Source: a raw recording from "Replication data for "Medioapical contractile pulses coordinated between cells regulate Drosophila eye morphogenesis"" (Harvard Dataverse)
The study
The authors film the apical surface of the retina in intact Drosophila pupae, through the opened pupal case, during lattice remodelling. Each ommatidium has four central cone cells and two primary pigment cells, framed by secondary (edge) and tertiary (corner) lattice cells and bristles. Medioapical means the middle of a cell's apical face, as opposed to its junctions.

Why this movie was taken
It is one of several recordings in which a 740 nm two-photon laser was aimed at the medioapical actomyosin of one lattice cell, here a secondary one. The eye is wild type apart from the reporters (inferred). Grey is Utr-GFP, marking F-actin (inferred); only the first of two recorded channels was deposited, so myosin is not shown. The laser came after the 5th frame, between about 4 and 5 s (the paper gives 6 s). The target is not marked. Confocal, 63x, single optical plane, 180 frames 1.0 s apart, about 3 min; 0.099 µm per pixel, field about 31 by 28 µm. Pupal age is not in the file. Images are lightly smoothed with one fixed contrast; brightness may change with bleaching or focus.

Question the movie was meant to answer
What happens to F-actin and to cell shape, in the targeted cell and around it, after the medioapical network of one secondary lattice cell is ablated?

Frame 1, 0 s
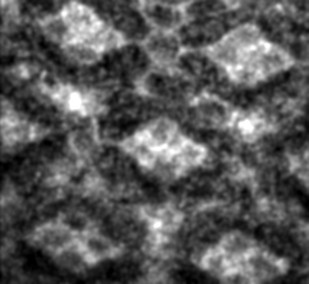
The fly's pupal retina is an epithelium still refining its hexagonal lattice. Each ommatidium holds four cone cells enclosed by two primary pigment cells, and secondary and tertiary lattice cells with bristle groups fill the spaces between. In this and other epithelia, myosin pulls on F-actin both along junctions and in a medioapical meshwork spanning the apical face; in pupal lattice cells that medial pool pulses from about 26 h after puparium formation (PMC12848579). The meshwork, anchored to the junctions, can draw the cell's apex inward against its neighbours' pull. Ablating it in one secondary cell asks whether it carries tension: if so, the apex should widen soon after the cut, and any later actin recovery might shrink it again.

The tissue is uncut here, so this is the baseline. Utr-GFP is strong across the diamond-shaped cone-cell clusters and brightest in compact foci at alternate corners of the lattice, where bristle groups belong, so these are probably bristle-cell actin rather than pulses. The surrounding primary cells have little F-actin in this plane. Secondary cells span the edges between neighbouring ommatidia; one, between the two upper clusters, has a clear actin rim around a sparser, mottled middle. Others, including the one just below the right-hand bristle group, carry diffuse, mottled actin with blurred borders and no obvious gap. A single frame cannot show whether any meshwork is contracting, and the target remains unidentified.

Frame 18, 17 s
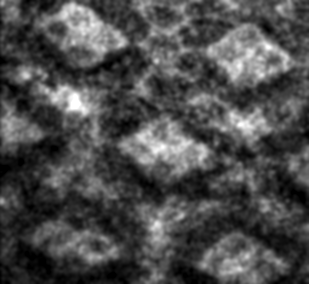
One secondary cell is losing medial F-actin where the laser probably struck. Just below the right-hand bristle group, on the edge between the central and right-hand ommatidia, mottled actin thins within about 4 s of the cut and is roughly halved by 17 s. It leaves a dark patch about 2 µm across, still shallow and elongated across the lattice edge. The onset straight after the laser makes this cell the likely target. The patch deepens gradually rather than springing open, as a severed meshwork might if it retracts against viscous cytoplasm, although local filament loss would look similar. The cell's junctions are too blurred to show whether its apex has widened, and neighbouring cone clusters and bristle groups keep their positions.

Elsewhere, the secondary cell between the two upper clusters shows a less distinct F-actin rim while its mottled middle comes to match it, with its outline roughly the same size. Actin edges also soften in the lattice cell beside the right-hand bristle group and along the border left of the central cluster, and that bristle focus dims. Such scattered fading probably reflects slight defocus rather than coordinated actin loss.

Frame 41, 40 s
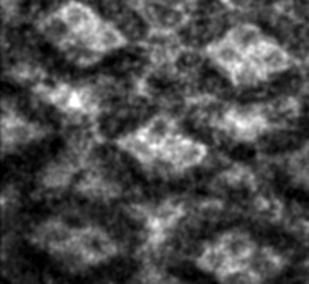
The targeted secondary cell is losing its medial F-actin over a widening area. Below the right-hand bristle group, the patch that began thinning within seconds of the cut is almost empty by 40 s, and its equivalent diameter has grown from about 1.9 to 2.2 µm while it becomes rounder. Slow, continued opening fits a meshwork under tension whose cut edges retract against viscous cytoplasm; in frog embryos, cutting medial-apical F-actin opened cell apices by about 3 µm in 18 s (PMC6424563). Spreading filament loss or a laser-made cavity could also enlarge the gap, and the cell's junctions are not clear enough to show that the whole apex widened. Neighbouring clusters and bristle groups shift by only about 0.3 µm or less, so any pull on them is small.

In the lattice cell between the central and upper-right clusters, the arched F-actin edge dims modestly after 25 s. Cone cells, especially in the central cluster, become more sharply outlined meanwhile, which argues against bleaching alone but is what a small focal shift could produce. The secondary cell between the upper clusters stays mottled and similar in size.

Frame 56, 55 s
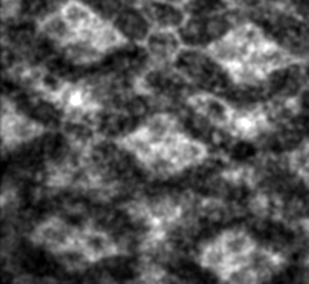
The targeted secondary cell's medial gap is still opening about 50 s after the cut, with no F-actin returning inside it. The gap below the right-hand bristle group now has a sharp margin, measures about 2.35 µm across, and is darker than any nearby primary cell. Its expansion has slowed since the first half-minute, as expected if released tension is relaxing against surrounding drag, although the cell's own junctions still cannot be separated from the gap margin.

The untouched lattice cells regain distinct F-actin borders without widening. The secondary cell between the two upper clusters again has a continuous, polygonal actin rim around a sparser middle, as at baseline, and the junctions of the paired primary cells running from it to the cone-cell tips become crisp. An intact rim and straight junctions mean the junctional network there has not collapsed, though shape alone does not measure tension.

Beside the right-hand bristle group, the lattice cell's arched edge returns from about 45 s, ending as a loop around a small actin-poor middle. Its return along its former course, while separate cells and bristle foci sharpen together, suggests the earlier dimming was mostly a focal shift, although junctional actin recovery or medial clearing could contribute.

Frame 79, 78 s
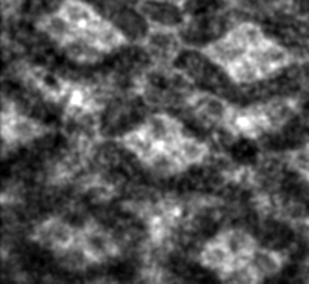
The targeted secondary cell keeps opening its medial gap, just below the right-hand bristle group on the edge between the central and right-hand ommatidia. Between 55 and 78 s the nearly F-actin-free area grows by roughly a fifth, from about 2.35 to 2.6 µm across, and rounds up as its margin advances toward the bristle group. Nothing refills it, so the cell has not rebuilt a medial meshwork in the first 70 s. The continuing but slowing growth fits viscous relaxation after loss of medial tension; a cavity left by the laser could expand too. The neighbouring cells barely move, so they and the junctions appear to limit the opening.

The looped lattice cell just above behaves differently: faint, mottled actin encroaches on its actin-poor middle from about 70 s as its arched edge weakens. Medial actin may be reassembling, though a focal shift could do the same. Compact F-actin foci appear within the upper-left and central cone-cell clusters by 74 s, probably local assembly unrelated to the cut.

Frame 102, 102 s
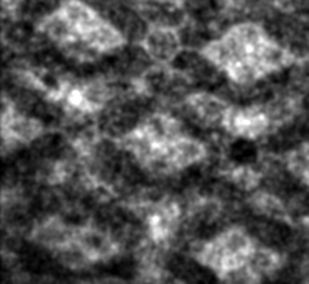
The targeted secondary cell still has no medial F-actin, and its gap is approaching a stable size. Below the right-hand bristle group the gap changes little between 78 and 102 s, at about 2.6 µm across, but becomes rounder, as its margin advances a little further toward the bristle group. A nearly balanced gap suggests that whatever drove it open is now matched by junctions and neighbouring cells. Its neighbours' meshworks fluctuate while it stays empty, which fits lasting local loss rather than an ordinary pulse.

The looped lattice cell beside the right-hand bristle group is regaining medial F-actin while keeping its apical outline. Its actin-poor middle is still open at about 82 s, mostly mottled over by 91 s, and remains filled at 102 s, when its arched edge is distinct again. A sharp edge together with a filled middle makes focus alone a weaker explanation. Actin probably assembled or flowed into the medial meshwork, but the cell does not visibly shrink, so there is no sign here that this actin is contracting the apex.

The secondary cell between the upper clusters keeps its size as its polygonal rim sharpens. In the upper-right cone cells, two compact actin foci persist from 82 s, far enough from the target to be probably independent of the cut.

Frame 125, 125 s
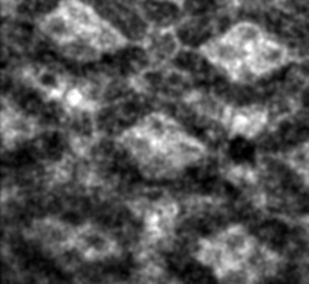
The targeted secondary cell shows no repair of its medial F-actin about two minutes after the cut. Its gap below the right-hand bristle group has nearly stopped growing, at about 2.7 µm across, and stays sharply bounded. Outward opening has ended without contractile closure, so the cell and its neighbours appear to have reached a new balance. A smaller actin-poor centre, ringed by actin, also persists beside the left-hand bristle group. It was already faintly present before the cut, is under 1 µm² in area and never becomes as dark, so it is probably a natural actin-poor spot and not a second lesion.

Actin in the looped lattice cell remains changeable. Its medial mottling dims by 113 s, its arched edge is visible at 117 s, and by 125 s the edge has weakened except for a patch at one end. The medial refilling was thus short-lived, either a brief actin pulse or focal drift, and the apex does not clearly shrink with it.

In the upper-right cone cells, one of the two actin foci fades from about 113 s while the other persists, probably reflecting local turnover. The polygonal secondary cell keeps its size, so its apex shows no net response.

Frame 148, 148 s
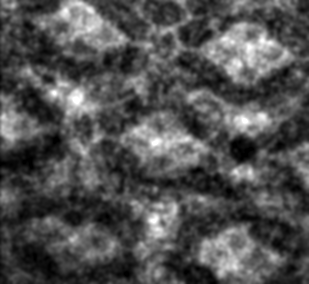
The targeted secondary cell holds its medial gap open almost two and a half minutes after the cut, while F-actin gathers at the gap's far end. The F-actin-free area below the right-hand bristle group stays about 2.6 µm across with no inward refilling. On its side away from the bristle group, a compact actin patch brightens by about a fifth between 120 and 148 s. This could be actin drawn or assembled at the edge of the lesion, in the targeted cell or in the tertiary cell beyond it, but blurred borders do not show which, and it does not close the gap.

The actin-poor centre beside the left-hand bristle group becomes only slightly smaller and fainter by 148 s, so this natural spot and the gap change independently. The looped lattice cell regains its arched F-actin edge by 144 to 148 s around a mottled middle, along its former course. This repeated return suggests that its apical border is stable while medial actin, or the focal plane, varies.

Between the left-hand and central ommatidia, the secondary cell gains a clearer actin rim around a sparser middle from about 133 s, while the polygonal secondary cell loses rim definition on its lower side. These opposite changes fit independent local turnover or slight tilt better than tension spreading from a wound.

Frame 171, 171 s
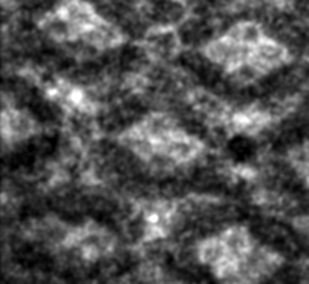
The targeted secondary cell is settled in its opened state, with no medial F-actin rebuilt and no contraction of the gap. The gap stays about 2.7 µm across and nearly circular, and only its margin softens at 171 s. Its middle is darker than the actin-poor primary cells, so it probably excludes even unbound reporter, as a laser-made cavity or vacuole would; simple bleaching of the reporter should have refilled from surrounding cytoplasm by now. The actin patch at its far end remains bright, so the surrounding cortex still assembles or retains actin even though it does not enter the gap.

In the looped lattice cell, the arched edge stays visible to about 159 s and then fades by 171 s, together with the middle. Because both weaken together, defocus or bleaching is more likely than filaments moving from border to meshwork.

The polygonal secondary cell's rim sharpens around 159 s, then concentrates along its upper border without shrinking the cell. The central cone-cell focus weakens and spreads at 171 s, probably through local turnover or defocus. Away from the target, the lattice ends this interval close to its starting geometry.

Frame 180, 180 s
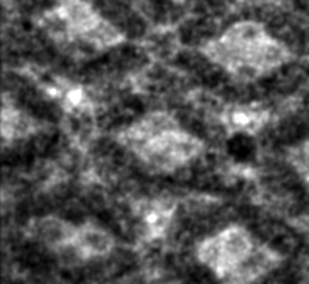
The targeted secondary cell finishes the recording with its medial gap open and unrepaired. The gap is round, about 2.7 µm across, and regains a sharp margin by about 177 s, so the softening at 171 s was not the start of refilling. Any late change in its size is no larger than this edge sharpening can explain. The early opening followed by a stable size fits release of medial tension that junctions and neighbours then balance, but a cavity made by the laser could follow a similar course.

The looped lattice cell changes little, with faint medial F-actin, a weak arched edge and no visible narrowing. The polygonal secondary cell keeps its rim to about 177 s, then blurs slightly without a clear size change. F-actin in the central and upper-right cone cells becomes more even, probably through turnover, perhaps with slight defocus.

The target's junctions are unclear and myosin is unseen, so the movie shows lasting loss of medial F-actin and opening of the gap but cannot tell how far the whole apex expanded or how much load it had carried.

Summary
The pupal eye lattice is an epithelium in which actomyosin along junctions and across each apex is expected to balance neighbouring cells' pull. Over 3 min the ommatidia hold their arrangement, apart from slight common drift, while one secondary cell loses its medial F-actin and does not recover it.

That cell lies just below the right-hand bristle group, on the edge between the central and right-hand ommatidia. Its site carries mottled F-actin before the cut, begins to thin within about 4 s of it, and is roughly halved by 17 s. The gap then deepens and widens, from about 1.9 µm in equivalent diameter at 17 s to 2.2 at 40 s, 2.35 at 55 s and 2.6 at 78 s, and levels off near 2.7 µm from about 125 s to the end. It starts elongated across the lattice edge and rounds up. This timing makes the cell the target with good confidence, and gaps open in the same way at the laser site in sister recordings of this dataset.

Elsewhere F-actin fluctuates without net shape change. The polygonal secondary cell between the upper clusters shows a rim at 0 s, medial mottling at 40 s, a sharp rim at 102 s and a slightly blurred border at 180 s, with a steady size.

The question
Largely answered for F-actin, only partly for shape. The targeted cell loses medial F-actin within seconds and shows no refilling or closure by 180 s. The gap opens fastest early, slows over about a minute and then holds, as expected for viscous relaxation after loss of medial tension. The cell's junctions are not clear, so gap size cannot be taken as apical area, and a laser-made cavity could contribute. Neighbouring clusters and bristle groups shift by at most about half a micrometre, within residual drift. The one possible local response is a compact F-actin patch at the gap's far end, which brightens by about a fifth between 120 and 148 s. Unseen myosin and the lack of an uncut or sham control prevent a firm conclusion about tension.

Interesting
1. The gap rounds up gradually and excludes nearly all reporter, and is darker than the actin-poor primary cells. It could be a relaxed apex lacking cortex, or a laser-made vacuole or bubble. I am confident that it is new and follows the cut, but unsure what it is. Membrane and junction markers, z-stacks and sham-laser controls would separate these.

2. F-actin accumulates late at the gap's far end without closing it. It could be a cortical repair response in the target or its tertiary neighbour, or an unrelated pulse. I am moderately confident of the brightening and unsure of the cause. Myosin and junction markers in longer recordings would show whether a contractile border forms.

3. Cone cells form compact F-actin foci, clear in the upper-right cluster at 102 s and largely gone by 180 s, when that cluster is more even. They could be transient apical assemblies, probably unrelated to the cut. I am moderately confident that they change, less so of the cause. Volumetric imaging with an Arp2/3 reporter, plus Arp2/3 or formin knockdown in cone cells, would test their origin.

